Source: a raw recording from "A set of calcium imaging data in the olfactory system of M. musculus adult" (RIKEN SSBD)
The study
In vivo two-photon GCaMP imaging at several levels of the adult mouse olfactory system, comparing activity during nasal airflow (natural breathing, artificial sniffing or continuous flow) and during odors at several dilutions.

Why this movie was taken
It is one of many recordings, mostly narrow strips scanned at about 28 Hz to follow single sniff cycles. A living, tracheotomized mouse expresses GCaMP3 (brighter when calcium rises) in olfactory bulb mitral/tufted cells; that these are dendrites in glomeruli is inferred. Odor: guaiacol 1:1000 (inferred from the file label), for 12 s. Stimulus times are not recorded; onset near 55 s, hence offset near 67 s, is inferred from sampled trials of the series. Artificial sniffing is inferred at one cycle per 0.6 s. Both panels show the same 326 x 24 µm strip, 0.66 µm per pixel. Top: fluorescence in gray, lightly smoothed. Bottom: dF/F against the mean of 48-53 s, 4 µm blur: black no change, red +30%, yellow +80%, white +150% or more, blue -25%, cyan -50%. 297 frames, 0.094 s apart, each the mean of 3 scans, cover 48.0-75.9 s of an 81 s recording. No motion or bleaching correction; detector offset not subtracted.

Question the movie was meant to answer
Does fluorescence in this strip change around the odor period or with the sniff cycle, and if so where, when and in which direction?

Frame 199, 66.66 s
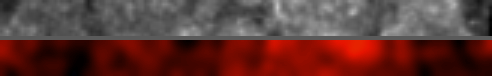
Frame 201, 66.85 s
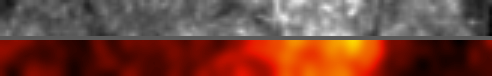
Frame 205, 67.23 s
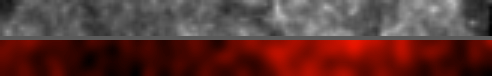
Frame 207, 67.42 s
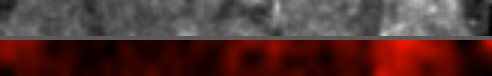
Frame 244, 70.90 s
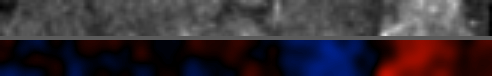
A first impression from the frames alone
A glomerulus only modestly excited by the odor becomes most active when the odor ends. Seen: in late odor the end neighbour pulses only between about 7-10% and 16-18% above baseline. As the leader misses its pulse, the neighbour jumps to 45% at 67.7 s, above its own odor peaks of 31-39%. It then pulses on a raised level that ebbs by about 73 s. The switch happens across one sharp border within about one sniff. Known: off-responses and lateral inhibition both occur in the bulb. Inference: guaiacol held this glomerulus down while also exciting it, or its receptor neurons give a true off-response. The pulses stay about airflow-sized, which suggests a tonic level added to them and not a higher gain. The neighbour later quiets while the leader stays suppressed, so the two are not simple mirror images.

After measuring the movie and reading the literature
A smell-processing unit surges when the odor stops
In a mouse's olfactory bulb, one processing unit that was mildly active during a 12-second smell became more active within about one sniff of the smell ending, while its strongly responding neighbour went quiet, clearly in three of four repeat trials and weakly in the fourth.

Glomeruli are the bulb's input units, and mitral/tufted dendrites inside them carry the output. In this strip guaiacol strongly drives one glomerulus (the leader) and mildly drives the bright one at the end. Does the end one surge when the odor stops?

Yes, clearly in three of four trials and weakly in trial 1. The two-cycle mean rises 8-17 points at offset while the leader falls 41-43 and then sits about 6-11% below baseline. Against an extrapolated trend, the step exceeds everything comparable in its trial in 3 of 4; in trial 1 it does not. The rise falls in the first sniff without a leader pulse. It then halves in about 2 s while the leader stays low, so the two are not mirror images.

Part of the claim is too strong. The raw peak after offset exceeds the odor peaks only in the main trial. Averaged over a sniff cycle, the post-odor level is the highest in 3 of 4 trials, or 4 of 4 after subtracting the signal in the adjacent dark gap, with trial 1 nearly a tie.

Usual artefacts do not explain it. Neighbours move in opposite directions across a sharp border, about 99% of the end glomerulus's pixels rise, and lateral shift is sub-pixel. The gray panel shows it too, so averaging and display are not the cause. Axial motion and a valve effect cannot be wholly excluded: there is no blank trial, and in trial 4 the left glomerulus also stepped up beyond its null.

The reader's tonic-not-gain inference holds: pulses after offset are not larger than at baseline beyond error. The inhibition story is weaker. In its favour, the end glomerulus starts late, and its pulses lag the left glomerulus by 24-57 degrees in late odor in 4 of 4 trials, mostly recovering after offset. Pulses shrink specifically in only 2 of 4. These are outputs only. Receptor rebound or falling concentration could look similar, and glutamate imaging elsewhere finds suppression largely inherited from input. That the bright neighbour is the source is untested.

The phenomenon is known. Offset-excited mitral/tufted glomeruli were described in awake mice, with release of inhibition proposed (PMC13066794), and OFF responses in 2-3% of glomerular regions and juxtaglomerular cells (PMC3578271). What remains is sniff-level timing under regular airflow in one glomerulus excited both during and after odor. The likely source paper could not be read and may already show it. I score this a reproducible new case of a known kind.

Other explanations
1. Peripheral cause (about 27%): receptor neurons of this glomerulus are partly inhibited or adapted and rebound. For: mitral/tufted suppression is nearly always mirrored in glutamate input (PMC8059884). Against: PMC13066794 argues sensory activity largely ceases at offset. Not separable here.
2. Falling concentration (about 15%): residual odor passes a dose that excites this glomerulus more than the full dose. For: non-monotonic mitral/tufted glomeruli exist (PMC11908152); the left glomerulus stays slightly raised after offset. Against: the leader drops below baseline at once. Needs other doses or a PID trace.
3. Valve or airflow change at offset (about 6%). Against: left glomerulus, airflow-driven at baseline, is within its detrended null in 3/4, and end pulses are not above baseline. For: left exceeds its null in trial 4 (24.1 vs 18.8); no blank trial.
4. Focus, motion or scatter (about 2%): leader and background gap fall as this rises, sharp border, sub-pixel lateral shift. Axial motion cannot be measured in one plane.
5. Processing: 3-scan averaging, blur and colour display cannot create a rise opposite to the neighbour's fall, since the gray panel shows it too. The negative leader values depend on the chosen 48-53 s baseline; the end step does not.
6. Indicator decay: excluded, since the signal rises.

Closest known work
PMC13066794 (nearest; opened in passages): mesoscale two-photon imaging of mitral/tufted glomeruli in awake Thy1-GCaMP6f mice. Distinct glomerular groups respond at onset and offset, ON and OFF patterns are anticorrelated and persist, release of odor-evoked inhibition is proposed. Same: OFF-excited glomerulus while an ON glomerulus goes quiet. Different: awake, 5 s odors, not sniff-resolved in the passages read; nearly exclusive ON and OFF sets, whereas here one glomerulus is excited in both periods. Left as new: sniff-level timing and additivity to airflow pulses, in one glomerulus.
PMC3578271 (opened): OFF responses in 3% of responding juxtaglomerular cells and 2% of responding glomerular regions; rebound in 4 of 7 inhibited cells. Not mitral/tufted-specific.
PMC8059884 (opened): glutamate drive mirrors mitral/tufted suppression.
PMC6397952 (opened): mitral/tufted cells signalling concentration decrements within a sniff; spikes, not glomeruli.
PMC11908152 (opened): excited, suppressed and non-monotonic mitral/tufted glomeruli by dose.
PMC3610170 (opened): apparent offset responses from sniff bursts in awake mice; not applicable to a fixed 0.60 s cycle.

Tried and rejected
- Motion or refocus at offset: rejected as far as one plane allows.
- A general airflow step: not supported in 3/4 trials, but not excluded in trial 4, where the left glomerulus also exceeds its null.
- Higher sniff gain after offset: rejected; amplitudes are not above baseline beyond error.
- 'Above its own odor peaks' as a rule: rejected for raw peaks in 3 of 4 trials; kept for cycle means in 3 of 4, or 4 of 4 with background subtraction.
- My earlier reading of shrunken pulses in 3/4 as evidence of inhibition: narrowed to 2/4, since the left glomerulus shrinks similarly in trials 1 and 5.
- A separate OFF set of dendrites: not supported; the post-offset pattern resembles late odor (r 0.78-0.89) more than airflow (r 0.34-0.58), though sub-pixel shift and the shared baseline inflate the first.
- Exponential decay fits hit their bound and were not used.

